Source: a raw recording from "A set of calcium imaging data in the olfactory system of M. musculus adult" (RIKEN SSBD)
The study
Two-photon GCaMP imaging in living mice, from sensory neurons in the nose to their axon terminals and mitral/tufted cells in the olfactory bulb, comparing activity during nasal airflow and during odors at several dilutions.

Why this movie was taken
It is one recording of many, labelled as a blank (no odor, inferred from the file name) in a concentration series that includes mixtures containing acetophenone or guaiacol. The mouse is tracheotomized, with artificial sniffing at one cycle per 0.6 s (inferred). GCaMP3 brightens when calcium rises; the signal is from mitral/tufted cells, inferred to be dendrites in glomeruli. Both panels show the same 509 x 24 µm strip, 0.66 µm per pixel (enlarged 3x). Top: fluorescence in gray, fixed contrast, lightly smoothed. Bottom: dF/F against the mean of 48-53 s, with 4 µm blur: black no change, red +30%, yellow +80%, white +150% or more, blue -25%, cyan -50%. 207 frames, 0.106 s apart, each the mean of 3 scans, cover 48.0-69.8 s of a 73 s recording. Stimulus times are not recorded; odor onset in the other trials is inferred at about 55 s. No breathing trace and no motion or bleaching correction, so drift can mimic signal changes.

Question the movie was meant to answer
Without odor, does the fluorescence of this strip change over time, and if so where, when and in which direction?

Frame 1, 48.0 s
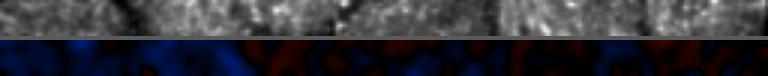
The strip most likely crosses several glomeruli of the olfactory bulb, where mitral and tufted cells spread their apical dendritic tufts. GCaMP3 fills the tufts as bright, mottled neuropil, split by dark gaps into stretches of roughly 80 to 140 µm, about the size of mouse glomeruli. The gaps are probably blood vessels or unlabelled cell bodies between glomeruli.

In other work, each glomerulus collects axons of sensory neurons expressing one odorant receptor. Their glutamate depolarizes the tufts and calcium enters, while periglomerular and short-axon cells restrain both the axon terminals and the tufts. Some sensory neurons also respond to the pressure of airflow, so artificial sniffing alone can drive a glomerulus, or engage inhibition that lowers its calcium. This blank trial asks what the network does without odor.

At the start the tufts sit close to their resting calcium. The glomeruli in the first third of the strip are slightly below their 48-53 s mean, and elsewhere small rises and dips are intermixed, with no glomerulus strongly active. The shared dip could be a low phase of sniff-locked or spontaneous activity, but in one frame a small shift in focus, or noise, would look the same.

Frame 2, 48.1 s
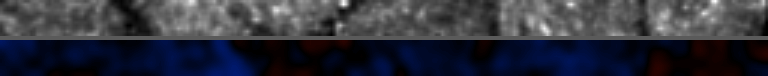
The tufts are still near resting calcium, and no glomerulus has become active. In about 0.1 s the slight dip has spread from the first third of the strip to the glomeruli past the middle, which went from mixed rises and dips to mostly a little below their 48-53 s mean. The last glomerulus, beyond a dark gap, stays at or slightly above its mean, as does a patch in the second stretch.

A calcium fall shared by neighbouring glomeruli could be tufts relaxing between sniff-driven inputs, or periglomerular and short-axon cells holding them down. GCaMP3 releases calcium with a half-time near 0.13 s at body temperature (PMC4630588), so it can show part of a real fall within one frame. Still, the dip is only about 3-6%, and slight tissue movement could add to it. Whether it recurs near the 0.6 s sniff cycle would help, although pulsatile movement could share that rhythm.

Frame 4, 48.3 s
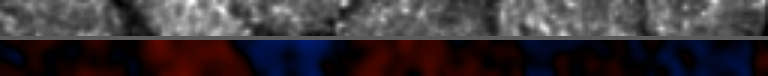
The tufts have moved in opposite directions over about 0.2 s, so the dip that neighbouring glomeruli seemed to share has broken up. Tufts just past the first gap climbed from about 6% below their mean through near zero to about 8% above it, and those in the middle stretch also rose. Between them, tufts that had been mixed or slightly high fell about 5% below their mean, as did parts of the last glomerulus.

The rise past the first gap stops at an oblique line of dark spots inside the second stretch, where the earlier dip also ended. That stretch therefore probably holds two glomeruli with separate inputs. A sniff-driven or spontaneous glutamate input to one glomerulus could raise calcium this fast, and inhibition could lower its neighbour's at a rate GCaMP3 can follow. All changes remain small, so slight movement is still possible. This weakens the idea of shared inhibition; a repeat about 0.6 s later would favour sniff coupling.

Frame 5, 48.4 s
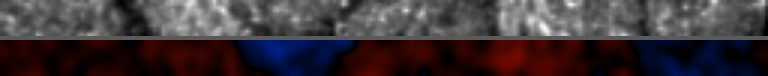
The tufts in the stretch beyond the middle one have gained calcium in about 0.1 s, moving from near or below their mean to about 6% above it and to about 12% at the edge nearest the gap. The middle stretch holds its earlier modest rise, and the rise in the first glomerulus past the first gap is fading. Fresh sniff-driven or spontaneous glutamate input could raise GCaMP3 signal this quickly. The new rise belongs to one glomerulus: it is strongest just past the gap and drops to the middle stretch's own level on the other side, with the two merging in the gap only because the map is blurred. The dark gaps barely move, so a sideways shift is unlikely, but a slight focus change could brighten the near edge.

The tufts beyond the oblique line of dark spots stay below their mean for a second frame, as does much of the last glomerulus. This modestly supports two separate glomeruli in the second stretch, and persistence fits ongoing inhibition or a trough between inputs better than single-frame noise. All changes remain well below 30%, so none yet counts as a response.

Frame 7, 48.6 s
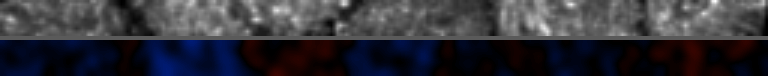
The tufts have nearly swapped signs in about 0.2 s, passing through near-zero values. The first stretch and the glomerulus past the first gap fell below their mean, as did the near half of the middle stretch. Tufts beyond the oblique line of dark spots rose from below to slightly above, as did parts of the last glomerulus. The rise beside the gap after the middle stretch lingered briefly, then faded without growing into a response.

This resembles the pattern at 48.0-48.1 s, about one sniff cycle ago: first third low, second-stretch patch and last glomerulus at or above the mean. Airflow-driven input with different phases in different glomeruli could produce this, but one loose match may be chance. The repeated switch at the oblique line supports two glomeruli there, though uneven focus movement would also follow anatomy. The rapid reversal weakens my earlier argument from persistence for sustained inhibition. A fall of about 12% in 0.2 s past the first gap is within GCaMP3's reach, given its half-time near 0.13 s at body temperature (PMC4630588), so the speed alone does not point to movement.

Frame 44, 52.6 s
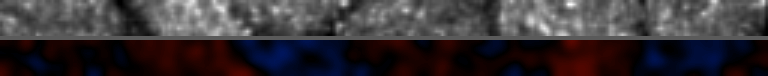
The tufts have not settled at a new calcium level over these four seconds; they still swing modestly around their mean, and the strip's anatomy is unchanged. Because this interval lies within the 48-53 s baseline, it cannot show a lasting rise from that mean.

The swings are now clearly rhythmic, at about 1.67 per second, the sniff rate. In the latest cycle, the glomerulus past the first gap went from high to low within about 0.3 s, then returned to high by 52.6 s, while tufts beyond the oblique line of dark spots did the reverse. The stretch before the last glomerulus rose, dipped and rose again about 0.1 s later. Most glomeruli repeat a swing of 3-7% either side of the mean, whereas the last one twice gave a single larger pulse, near 8% at 49.3 and 51.7 s, perhaps a brief spontaneous burst.

Airflow-sensitive input, with inhibition setting different phases, could drive this; tufted cells lock to sniffing without odor in other work (PMC7378796). The phase is nearly uniform within each glomerulus and jumps at its border, and the gaps stay in place to within a fraction of a micrometre, so sideways movement is an unlikely source. A small sniff-locked change of focus is not excluded.

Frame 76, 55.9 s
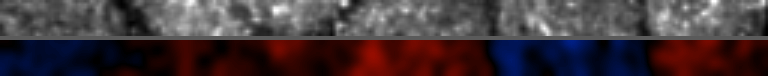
The tufts still swing with the sniff rhythm, but two glomeruli now respond more strongly than in any earlier cycle. The glomerulus past the first gap rose first, after slightly raised peaks at 54.4 and 55.0 s (about 12% and 11%), and reached about 22% at 55.5 s. The middle stretch followed, climbing from about 6% below its mean at 55.3 s to about 24% above it by 55.6 s, then falling only to about 10% by 55.9 s. Tufts beyond the oblique line of dark spots kept their usual opposite swing. The last glomerulus rose later, to about 10%, while the stretch before it largely missed its expected peak and the first stretch dipped to about 7% below its mean.

This staggered order, with sharp stops at the gaps and an unchanged glomerulus between the two active ones, fits separate inputs better than one shared tissue shift. The dips elsewhere could be lateral inhibition from the active glomeruli, although only one cycle shows them.

Odor would start near 55 s in other trials, so a valve-related airflow change or residual odor may have strengthened the input. One strong cycle could equally be spontaneous variation, and uneven focus movement remains possible; only persistence would indicate a response.

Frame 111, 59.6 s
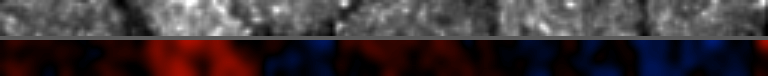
The tufts of two glomeruli have gone through a clear calcium response lasting several seconds, carried on top of the sniff rhythm. The middle stretch peaked first, at about 32% near 56.2 s, and its successive peaks then shrank to about 23%, 17%, 13% and 8% by 59.1 s, when it again swung from modestly above its mean to slightly below. The glomerulus past the first gap peaked later, at about 27% near 56.8 and 57.3 s, and faded more slowly: its peaks were still about 17% at 59.1 s and 14% at 59.6 s. Its troughs stayed at or above its mean, so its average was raised as well as its swings.

The stretch before the last glomerulus joined weakly, peaking near 13% at 56.9 s, and the first stretch rose a few percent. Tufts beyond the oblique line, between the two most active glomeruli, kept swinging as before in opposite phase, which again supports two glomeruli there.

A slow focus drift should not give neighbouring glomeruli different onset times and decays while sparing the one between them, so sensory input is more likely. Quick fading in the middle stretch could be adaptation of the sensory neurons or growing local inhibition. Persistence over several sniffs makes chance variation of one cycle unlikely, and the start near 55.4 s fits a valve-related airflow change or trace odor.

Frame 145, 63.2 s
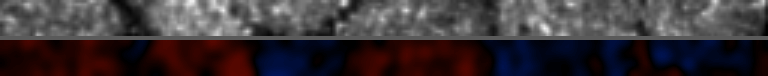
The tufts of the middle stretch have produced a second calcium response, while the first response in the glomerulus past the first gap has ended. The middle stretch was back to its ordinary swing by about 60 s and reached about 6% below its mean near 61.3 s. It then rose abruptly to about 12% at 61.5 s, 20% at 62.1 s and 14% at 62.7 s, and was only a few percent above its mean at 63.2 s. In the glomerulus past the first gap the peaks held near 15% at 60.3 and 60.9 s, then dropped through 12% at 61.4 s to 6% at 62.1 s, and its troughs were clearly below its mean again by 62.4 s.

The first stretch almost stopped cycling from about 61.1 to 61.9 s, lying 2-3% below its mean, while tufts on both sides of the oblique line kept swinging. Sniff-locked movement would hardly spare one stretch, so these swings are probably mostly neural; inhibition or a brief loss of airflow drive could silence them. The last glomerulus stayed slightly below its mean.

In odor trials of this series, responses start near 55.3-55.6 s and begin to collapse near 61.4 s. The two rises of the middle stretch thus fall at the apparent opening and closing of the valve, which favours an airflow change or trace odor over spontaneous activity.

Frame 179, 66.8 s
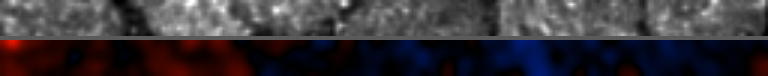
The tufts again cycle with the sniffs around resting calcium, with no strip-wide response. The middle stretch lost its second rise by about 64 s, and now lifts only about 2% above its mean near 66.3 s and spends most of the cycle below it. The glomerulus past the first gap is back to swings of about 8% either side of its mean, as before 55 s.

The order of peaks is familiar: the glomerulus past the first gap near 66.3 s, the stretch before the last glomerulus near 66.4 s, then tufts beyond the oblique line at about 8% near 66.6 s. That this order survived both responses suggests a fixed sniff phase for each glomerulus. The first gap looks broader when its neighbouring glomerulus dims, but its edges hardly move, so the dimming itself explains that, and any sniff-locked movement is small.

One small patch at the outer end of the first stretch stays raised from 66.4 s through 66.8 s, when the rest of that stretch dips and recovers. The patch still follows the sniffs, falling to about 4% and rising again to about 12%, on a slightly higher level than its neighbours. A more active dendrite could do this, but at the strip's edge, slow drift bringing in brighter tissue is equally plausible.

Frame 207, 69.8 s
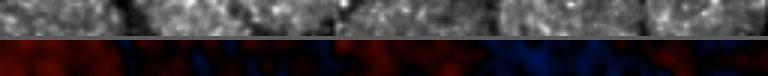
The mitral and tufted cell tufts end the movie mostly as they began, cycling with the sniffs near resting calcium, with no lasting strip-wide response to the blank. In this last cycle, the glomerulus past the first gap is above its mean at 69.2-69.3 s, lowest at 69.6 s and back near it by 69.8 s. The stretch before the last glomerulus peaks around 69.4 s, and tufts beyond the oblique line peak with the last glomerulus at 69.6-69.7 s.

That order has been stable enough to suggest separate airflow-driven phases, and the falls, about 15% within 0.3 s at most, are within GCaMP3's reach (half-time near 0.13 s at body temperature, PMC4630588). The contrast at the oblique line changes as the phases swap because its two sides brighten in turn; a small sniff-locked focus change could add to this.

The first stretch is the exception. It is modestly raised across most of its width, averaging about 6% above its mean with peaks near 13% at 68.1 and 68.7 s, and touching its mean only at the troughs, as near 69.6 s. The edge patch at 66.8 s was therefore probably not one active dendrite. Slow drift or a small shift in resting drive could explain this.

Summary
The strip most likely crosses several olfactory bulb glomeruli, where sensory axons excite mitral and tufted cell dendrites and local interneurons restrain them. In other work, airflow alone drives some sensory neurons, and tufted cells lock to sniffing without odor (PMC7378796). Throughout the movie the tufts swung a few percent around resting calcium at the 0.6 s sniff rhythm, each glomerulus keeping its own phase.

From about 55.4 s two glomeruli responded on top of this rhythm. The middle stretch peaked first, at about 32% near 56.2 s, and faded within about 3 s. The glomerulus past the first gap peaked at about 27% near 56.8-57.3 s and stayed raised until about 62 s. The stretch before the last glomerulus rose weakly, to about 13% at 56.9 s, while tufts beyond the oblique line did not change. At 61.5 s the middle stretch rose again, to about 20% at 62.1 s, and settled by about 64 s. By the end most tufts were near baseline, with the first stretch raised by about 6%.

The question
Yes, the fluorescence changes although no odor was intended. Small rises and falls recur with the sniffs throughout, with opposite signs in some neighbouring glomeruli. Slower changes are increases confined to particular glomeruli: the middle stretch (55.5-59 s and 61.5-64 s), the glomerulus past the first gap (55.4-62 s), weakly the stretch before the last glomerulus, and late in the movie the first stretch. The last glomerulus lies slightly lower, by 2-3%, for most of the time after 57 s. I saw no strip-wide rise or fall and no general bleaching. Distinct time courses in neighbouring glomeruli make the two main responses probably neural. The movie cannot tell whether odor or airflow caused them, nor whether this trial was truly odor-free.

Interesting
1. The blank looks like a faint copy of an odor trial. In four odor trials of this series, the same two glomeruli respond from 55.3-55.6 s, to about 105-130% in the middle stretch and 70-140% past the first gap, and responses begin to collapse near 61.4 s. The blank's two onsets, about 55.4 and 61.5 s, match those times. Trace odor in the line or a pressure change when the valve switches are both plausible; spontaneous activity is less so. I am confident of the rises and their timing, unsure of the cause. Valve switching with fresh tubing and an odor and pressure sensor at the nose would separate these.

2. Neighbouring glomeruli keep fixed sniff phases. The first and middle stretches peak with the glomerulus past the first gap, the stretch before the last follows about 0.12 s later, and the tufts beyond the oblique line and the last glomerulus peak about 0.32 s later, half a cycle away. I think this is mostly neural. In odor trials the swings nearly vanish from the first and middle stretches while those are suppressed, although the sniffing and the swings of neighbours go on, and the strip hardly shifts sideways. The falls are not too fast for GCaMP3, whose half-time is near 0.13 s at body temperature (PMC4630588). A small focus contribution remains possible; a calcium-insensitive red marker and a pause in sniffing would test it.

3. The sniff phase jumps at the oblique line of dark spots, and in odor trials the two sides respond with different sizes and time courses. I am fairly sure the second stretch holds two glomeruli. A z-stack would confirm this.

